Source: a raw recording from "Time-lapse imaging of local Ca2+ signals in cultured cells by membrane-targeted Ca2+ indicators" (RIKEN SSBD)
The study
Indicators anchored to the plasma membrane (Lck) or the cytosolic face of the ER (OER) were used to image Ca2+ in dissociated rat cultures. Targeted indicators also detect Ca2+ diffusing from elsewhere, so a signal does not prove its source.

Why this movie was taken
It is one of five recordings. One hippocampal and one cortical astrocyte were each filmed twice, first with Lck-RCaMP2, then OER-GCaMP6f; the fifth shows a neuron. Here a rat hippocampal astrocyte in neuron-astrocyte culture, co-transfected with both indicators, is shown in Lck-RCaMP2 only (brighter when Ca2+ rises beneath the membrane). Its OER recording began 4 min later. No stimulus; 241 frames, about 0.5 s apart, 0 to 119.8 s; 0.263 µm/pixel (archive value), each panel about 135 µm wide. Left: lightly smoothed fluorescence, fixed contrast, not bleach-corrected. Right, same field: smoothed dF/F, black-red-yellow-white from 0.03 to 0.30, against a running median of about 40 s; amplitudes are understated, and decreases and slow changes do not show. Fine speckle is noise; small movements can give spots. Background was subtracted; no motion correction.

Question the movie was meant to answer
Does near-membrane Ca2+ change in this unstimulated astrocyte and, if so, where, when and how far?

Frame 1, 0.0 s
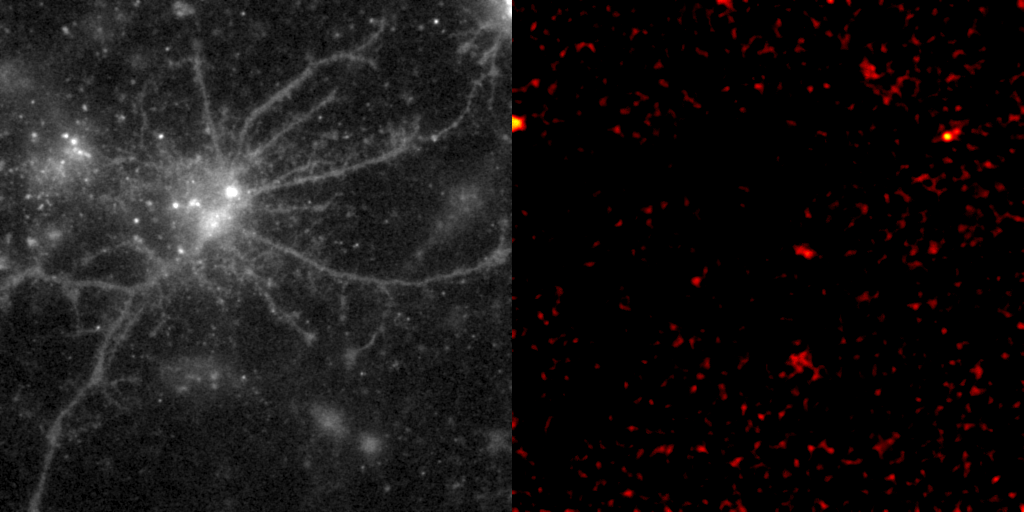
This astrocyte is resting, with no cell-wide Ca2+ rise; at most a few small sites may be active. It carries Lck-RCaMP2 on the inner face of its plasma membrane, so the sensor outlines a bright, thick cell body, long branching processes and a haze of fine side branches. Part of another labelled cell enters at the upper corner, and its branch approaches this astrocyte's processes. The very bright puncta around the soma are probably indicator in internal vesicles or aggregates, since brightness at rest mostly reports sensor amount and membrane thickness, not Ca2+.

In other astrocytes, Ca2+ enters through membrane channels and exchangers or leaves the ER through IP3 receptors, and pumps then clear it. Brief local events in thin processes can occur without a somatic rise, partly because a small volume needs little Ca2+. The recording asks whether such events arise here without a stimulus, and whether they spread.

Against the running baseline, the soma is silent. The two strongest rises are compact: one where the two cells' branches meet, the other at the edge of view, away from any process of this astrocyte. Weaker ones sit on a process just beyond the soma and near a distal branch tip, and a diffuse patch lies near the end of a lower process. One frame cannot separate these from movement or noise; persistence and spread will decide.

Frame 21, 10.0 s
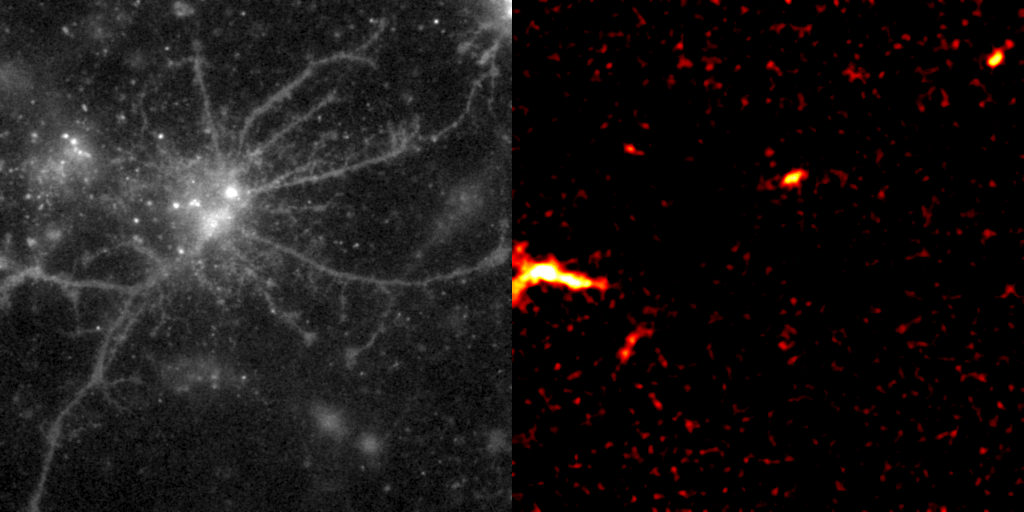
The astrocyte is spontaneously active, and one process now generates a much larger Ca2+ event than any before. The side process opposite the neighbouring cell's contact is lit along about 25 µm, from the edge of view inward past its fork. The fork flickered weakly at 5 s, but the large rise appeared only at 9.5 s, over about 10 µm around the fork with a separate patch on its lower arm at the edge of view. Within 0.5 s it reached about 12 µm farther toward the soma and joined the edge. Lck-RCaMP2 brightens there without the process visibly shifting, so movement is an unlikely cause. Growth both ways from the fork fits regenerative release, perhaps through IP3 receptors, although membrane influx, or entry from beyond the field along the lower arm, is possible.

Smaller events come and go independently. The outer part of a shorter ascending process and the short lower process's swollen tip both flashed strongly at 3.0 to 3.5 s, and the straight ascending process did so over about 13 µm at 7.5 s. A perisomatic site recurred between 3.0 and 8.5 s; the thick descending process peaked near 8 s and is weakening. A fine branch of the contact-bound process has flashed twice, and the neighbour is active too. The soma shows no broad rise, so activity remains compartmentalised. The rise at the cell-cell contact had gone by 1.5 s, leaving it unconfirmed. The diffuse patch beside the short process has drifted about 4 µm without following a process, so it may be a moving labelled particle.

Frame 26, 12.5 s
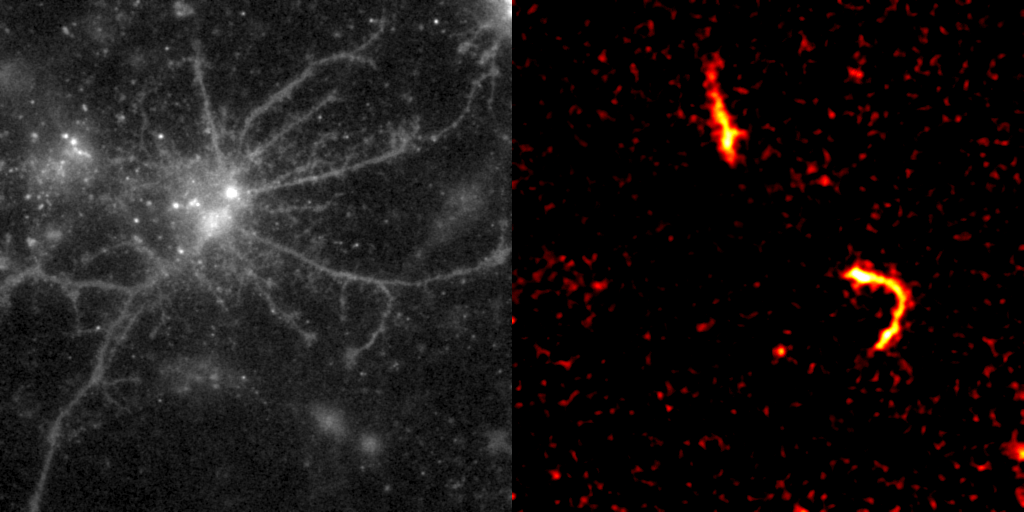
Ca2+ activity has moved from one process to others: the large side-process event ends while two separate branches ignite. In the first, the Lck-RCaMP2 signal crept about 6 µm toward the soma between 10 and 11 s, weakened sharply by 11.5 s and is now almost gone. Pumps and exchangers probably outpaced a failing source there, since the rise died before reaching the cell body.

The ascending process began with a proximal focus at 11 s, was weakly active along its length by 11.5 s, and is now bright over about 28 µm. The hooked side branch flickered mid-branch from 11 s, then within the last 0.5 s lit up over about 30 µm, including a stretch of its parent process but not the parent beyond the branch. That is faster than typical astrocyte waves, so several release or entry sites probably fired almost together; a local trigger is plausible, but the Ca2+ source is unresolved.

The perisomatic, descending-process and neighbour events have faded. The soma remains silent, so nothing visible links these events through it.

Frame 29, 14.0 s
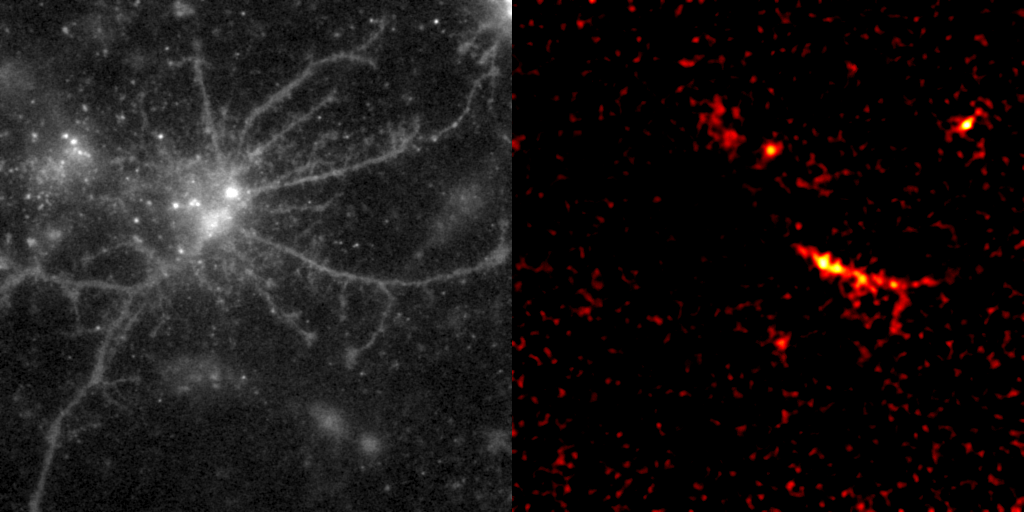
The hooked-branch event is now travelling: Ca2+ is clearing from the side branch while the parent process lights up nearer the soma. The Lck-RCaMP2 front advanced about 13 µm somaward in 1.5 s, with most of that gain in the last 0.5 s, and the brightest site shifted with it. A moving peak argues against simple diffusion from the first site. Local release or entry was probably recruited in steps, perhaps by Ca2+-sensitised IP3 receptors. The rise also leaks into fine side branches and weakly into the parent beyond the branch point, which was silent before, so that junction delays spread rather than blocking it.

The front lies roughly 10 µm short of the soma, which shows no rise. The ascending process faded nearly to baseline without reaching the soma.

A compact site on the neighbour's branch, near the contact, flashed at 13.5 s and is weakening. This supports the earlier contact rise being real, but does not show transmission between the cells. A new focus near the soma has appeared only in this frame.

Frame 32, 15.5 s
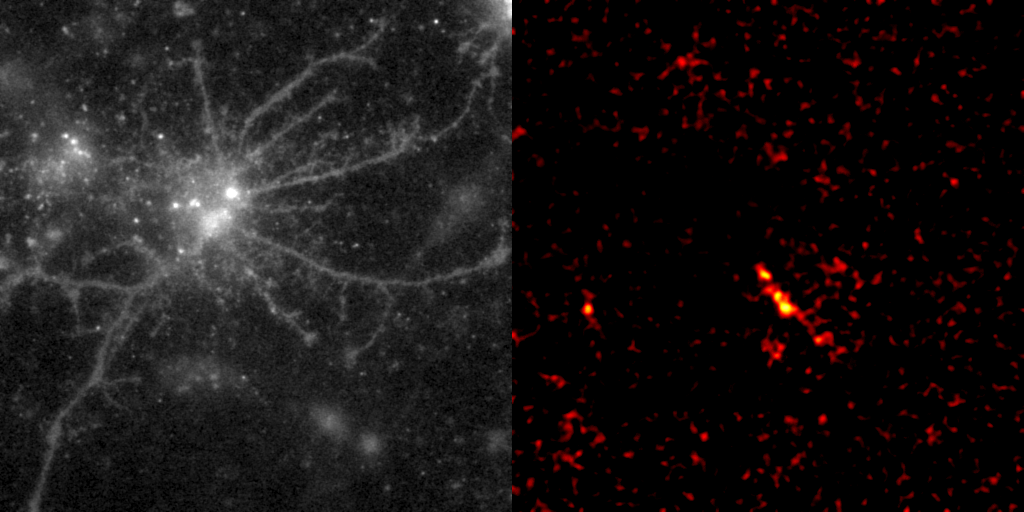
The travelling Ca2+ event has failed before reaching the soma, and a different process has ignited. On the parent of the hooked branch, the Lck-RCaMP2 front stalled at its 14.0 s position, roughly 10 µm short of the cell body. The signal then shrank, dimmed and was nearly gone by 15.5 s. Clearance, dilution into the thicker proximal process, or receptor inactivation could explain the stall.

Within the last 0.5 s, the neighbouring short process brightened over about 29 µm, from near the soma toward its swollen tip. Its beaded peaks suggest several release or entry sites firing almost together, too fast to resolve an origin. No visible Ca2+ bridge joins it to the dying event, so independent ignition is likelier than spread, though a shared trigger remains possible.

The ascending process re-fired at 14.5 s and quickly faded; the perisomatic and neighbour-cell foci also died. A side branch across the soma holds a compact rise since 15.0 s. The soma remains silent.

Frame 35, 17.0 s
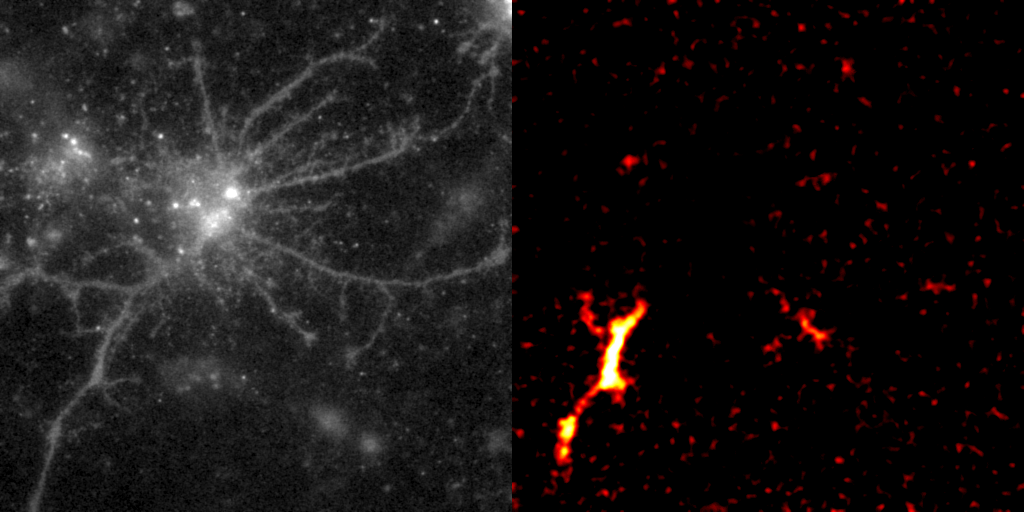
The thick descending process, which last peaked at 8.5 s, is firing again, now in the strongest event so far. Lck-RCaMP2 first rose at a distal focus at 16.0 s, with a faint flicker near the side-branch junction about 18 µm closer to the soma. By 16.5 s that nearer segment was active, still separated by a dim gap. Within another 0.5 s the active stretch joined up over roughly 45 µm, and the nearer segment exceeds the display range. The process brightens without shifting.

The gap and the stronger second site argue against Ca2+ simply diffusing inward. Separate release or entry sites probably fired and merged, perhaps through Ca2+-sensitised IP3 receptors, with the thin stretch between filling last. The small side-branch rise, present since 15.0 s, lengthened and now reaches toward this process; it may have helped trigger it, but the distal focus brightened independently.

The signal ends about 20 µm short of the silent soma. The short process faded by 16.5 s, then brightened weakly near its tip.

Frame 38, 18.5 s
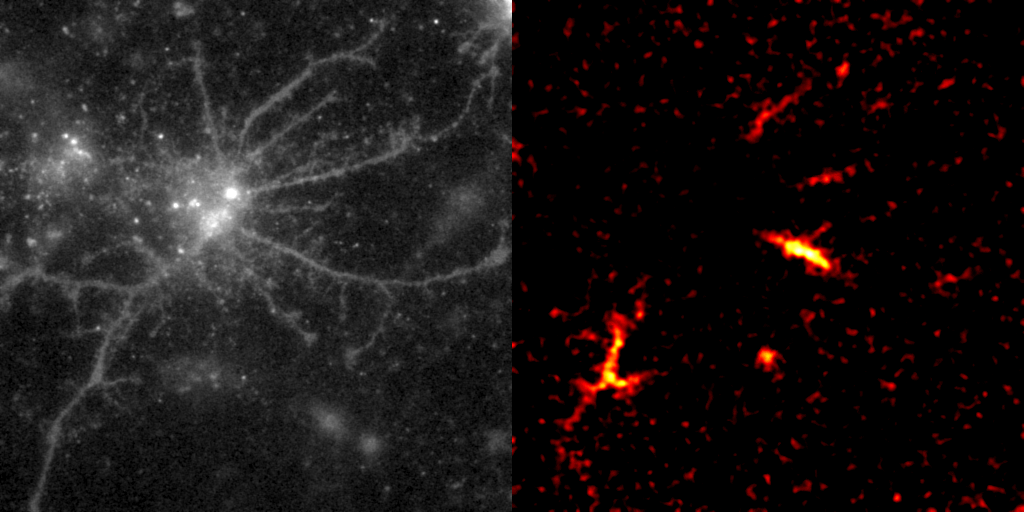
Ca2+ is being cleared from the descending process while the parent of the hooked branch fires again, close to the soma. In the descending process, Lck-RCaMP2 stayed beyond the display range until 17.5 s and gained about 3 µm toward the soma, then fell to a patchy remnant by 18.5 s. The signal also lengthened into small twigs at the distal junction, where it lingers. Pumping and exchange, with some diffusion into twigs, could explain this.

The parent's new event began at 17.5 s as a focus near where the earlier front had stalled. Within 0.5 s it grew both ways to about 18 µm, and it now reaches the soma's edge without a somatic rise. That stretch can evidently generate or carry Ca2+ only about 2 s after the first event faded, so lasting inactivation or simple dilution is a less likely cause of the stall.

The long ascending process also lit focally at 17.5 s, then widened to about 20 µm while dimming, as expected if Ca2+ spreads without strong regeneration. The compact site below the soma, obvious since 17.5 s, continues the patch that lay beside the short process at the start. It has drifted about 8 µm in a nearly straight line off any process, so a moving labelled particle fits better than a Ca2+ event.

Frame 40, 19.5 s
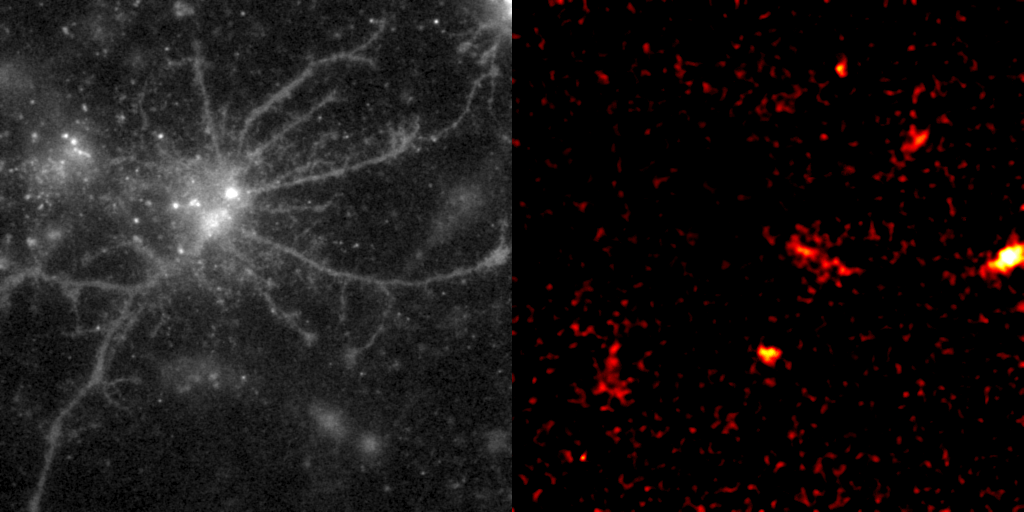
The distal end of the hooked branch's parent process has ignited while its proximal event dies, so one process holds two separate Ca2+ domains. Within the last 0.5 s, Lck-RCaMP2 rose beyond the display range along about 12 µm at the edge of view, and the raw fluorescence brightens there too. About 30 µm of process between the domains shows no clear rise, which argues against a wave carried outward from the soma side. Local release or entry is likelier, or spread from process outside the field.

The proximal parent faded over 1 s into a patchy remnant, widening slightly but not invading the soma. The descending process is nearly clear, as pumps and exchangers would produce.

On the process leading to the cell-cell contact, a weak proximal rise lasted until 19.0 s; now only its bushy tip is raised, seen in a single frame. The drifting site below the soma dips and rebrightens without spreading, as a labelled particle moving through focus might.

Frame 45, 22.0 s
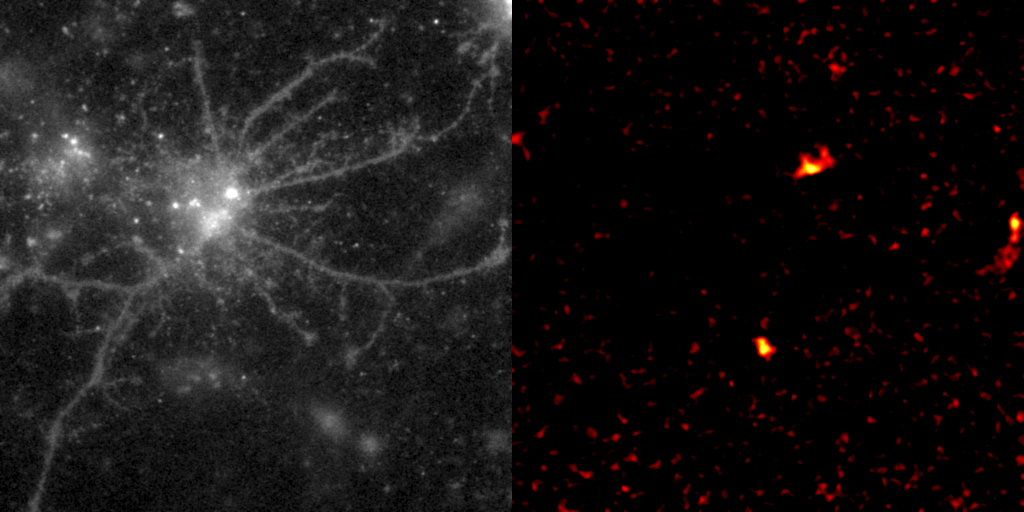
The large Ca2+ events have subsided, leaving small ones that start and fail locally. The proximal parent cleared by about 21 s. Its distal domain shrank, but at 21.5 s a new focus exceeded the display range about 9 µm away at the edge of view, and is now weaker. Recruitment of a second site, or entry from process outside the field, could produce this.

The long ascending process lit over about 12 µm at its midshaft at 20.5 s and faded within 0.5 s. The rise near the contact spread diffusely and was gone by 21.0 s. Now fine side branches of that contact-bound process are active: a focus at 21.5 s grew to about 11 µm, consistent with release or entry in thin branchlets. The soma remains silent.

Two other spots are probably not Ca2+ events. The site below the soma keeps drifting at roughly 0.4 µm/s, and a fainter one near the long ascending process has moved about 8 µm since the start. Both travel in nearly straight lines that match no process, so labelled vesicles or particles are the likelier explanation.

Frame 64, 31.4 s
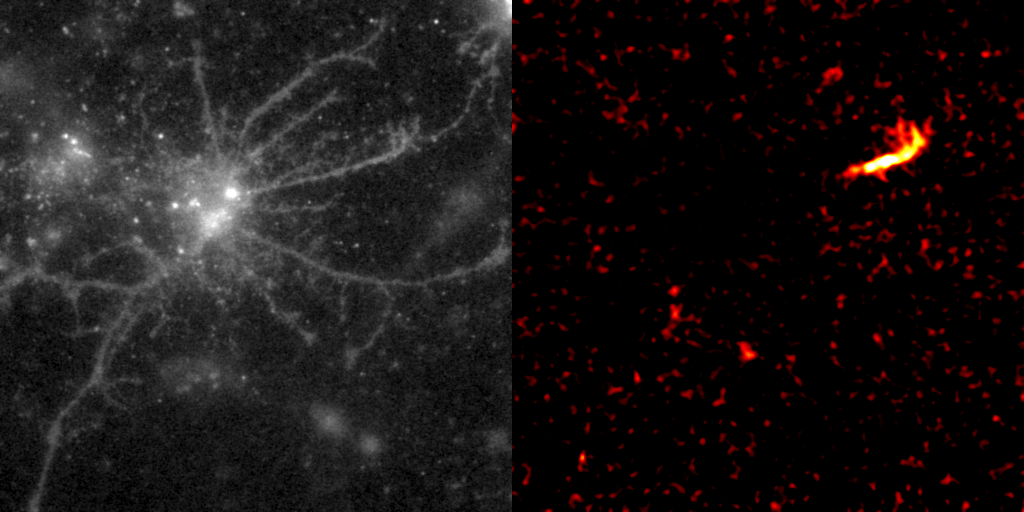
After a lull at 23.5 to 25 s, Ca2+ has ignited in the bushy tip of the contact-bound process and is travelling toward the soma. Lck-RCaMP2 was at baseline in the tip at 29.5 s and strongly raised across its branchlets by 29.9 s. By 31.4 s the peak had shifted about 12 µm down the shaft, roughly 8 µm/s, while the tip dimmed but stayed raised. The process also brightens in raw fluorescence. A strong peak moving into thicker process favours stepwise release or entry over diffusion alone; at 19.5 s this tip's weaker rise had dissipated, so a recruitment threshold is plausible. The front is about 20 µm from the silent soma.

The neighbour flashed at 27.5 to 28.5 s, before the tip was raised, but on a separate branch that does not run to the contact, and no signal bridges the gap. Transmission from it therefore has little support.

Brief rises occurred elsewhere from 25.5 to 28.5 s: strongly at the hooked branch's tip around 26 s and along about 13 µm of the inner side process at 26.5 s, then on a thin branch above the soma and on twigs beside the descending process. The drifting spot below the soma keeps moving as it fades.

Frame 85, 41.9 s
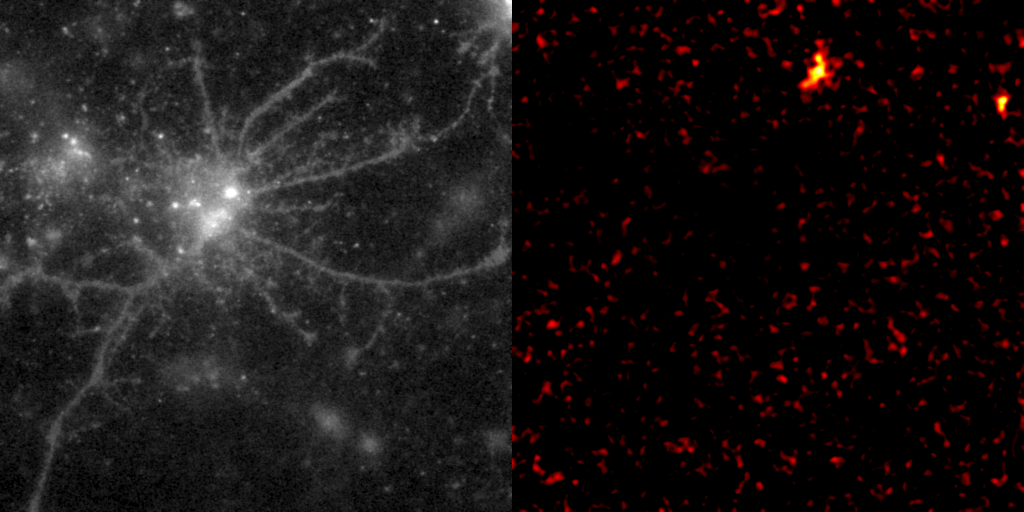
Ca2+ in the contact-bound process is cleared before its wave reaches the soma, and after a quiet spell separate sites ignite. By 32.9 s the Lck-RCaMP2 rise had collapsed to a weak focus that was no nearer the soma, with a fading bushy tip, and both were gone by 33.9 s. Clearance probably outpaced falling release or entry, as in the earlier failed waves.

No process showed a clear event between 34.9 and 38.4 s. A side twig of the straight ascending process then flashed at 38.9 s. The midshaft of the long ascending process ignited at 41.4 s and is now active over about 11 µm, with no rise between it and the silent soma. It fired at the same place at 20.5 s, which suggests a site prone to firing. The neighbour's branch outside the contact rose at 39.9 s, exceeded the display range from 40.4 to 41.4 s and is now fading; the contact is quiet, so there is no sign of transmission.

The site below the soma slowed after drifting about 15 µm and vanished by 36.4 s. The other drifting spot now passes close to the ascending midshaft, but the sudden brightening there is too wide and too brief to be its passage.

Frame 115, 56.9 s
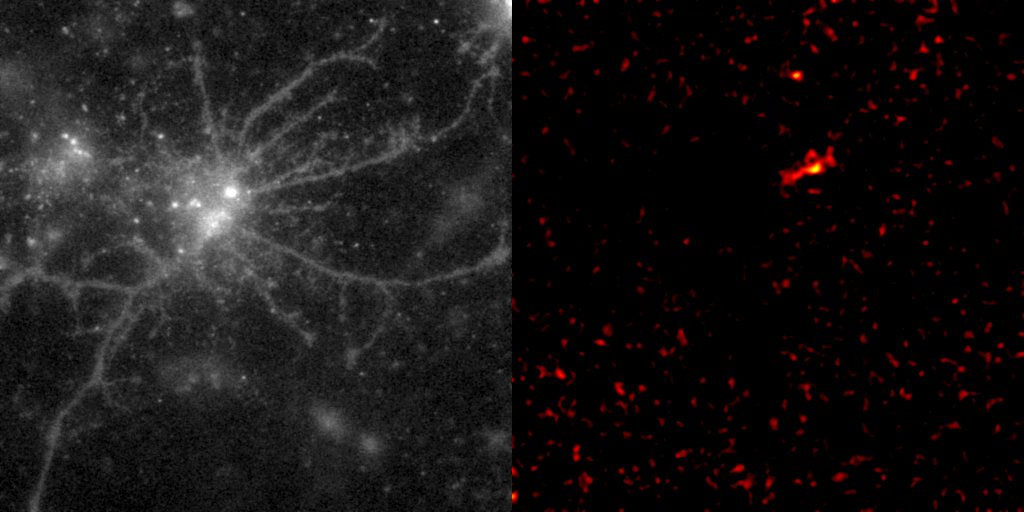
The astrocyte keeps refiring local Ca2+ events at sites used before, as expected of fixed hotspots. These could be IP3-receptor clusters, membrane channels or places where neurons supply transmitter, and this indicator cannot separate them.

The swollen tip of the short process fired strongly from 42.9 s over 10 to 13 µm and had cleared by about 45 s. Only at 46.4 s, after a quiet interval, did its shaft rise over about 14 µm, nearer the soma. This fits two separate ignitions better than one inward wave.

The distal end of the hooked branch's parent fired beyond the display range at 45.9 s and more weakly at 51.9 s, and was quiet between, so it recovers within about 5 s. The straight ascending process flashed over about 12 µm at 51.4 s and faded within a second.

Fine branchlets of the contact-bound process, last active near 22 s, fired from 54.4 s and exceeded the display range while their peak moved 6–7 µm outward; about 15 µm is still raised but fading. Spread need not run somaward. The weak spot near the long ascending process is the drifting object, not a refiring of its midshaft. The soma stays silent.

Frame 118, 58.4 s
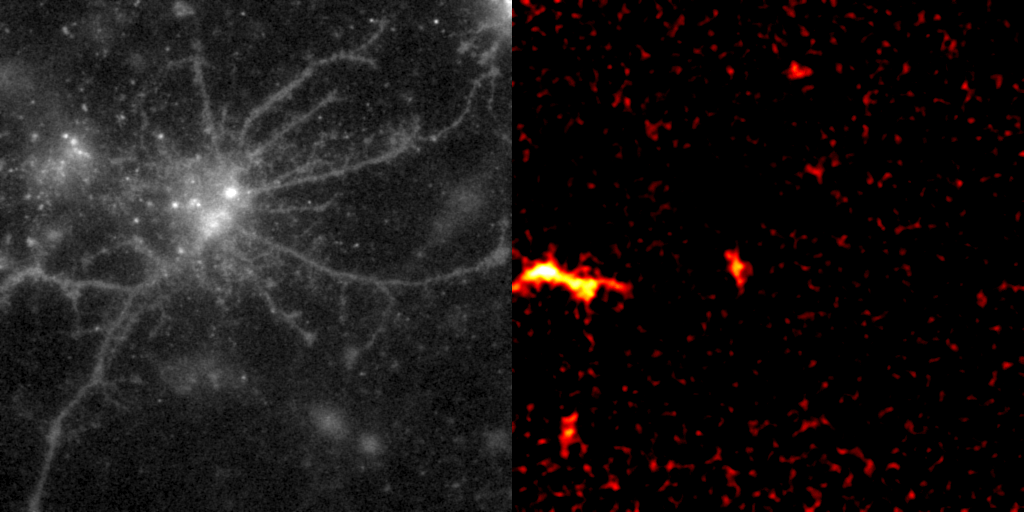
The side process opposite the cell-cell contact has reignited, its first large event since about 10 s, so this arm's Ca2+ machinery remains excitable. Lck-RCaMP2 rose from baseline along about 23 µm within 0.5 s, by 57.4 s, then lengthened only about 4 µm somaward over the next second while reaching the edge of view and filling side twigs. The two peaks stayed roughly in place. Near-simultaneous release or entry at several sites, followed by slower diffusion or weak recruitment, fits better than one travelling wave.

A compact site just below the soma appeared in the same 0.5 s and grew to about 11 µm, with roughly 29 µm of silent space between them. A shared trigger, such as neuronal transmitter, is possible, but so is coincidence. The distal descending process then rose weakly at 57.9 s and more strongly at 58.4 s, again without a visible bridge.

The contact-bound branchlets shrank to a focus and nearly cleared. The small spot near the long ascending process is still the drifting object and says nothing about Ca2+ there. The soma remains silent.

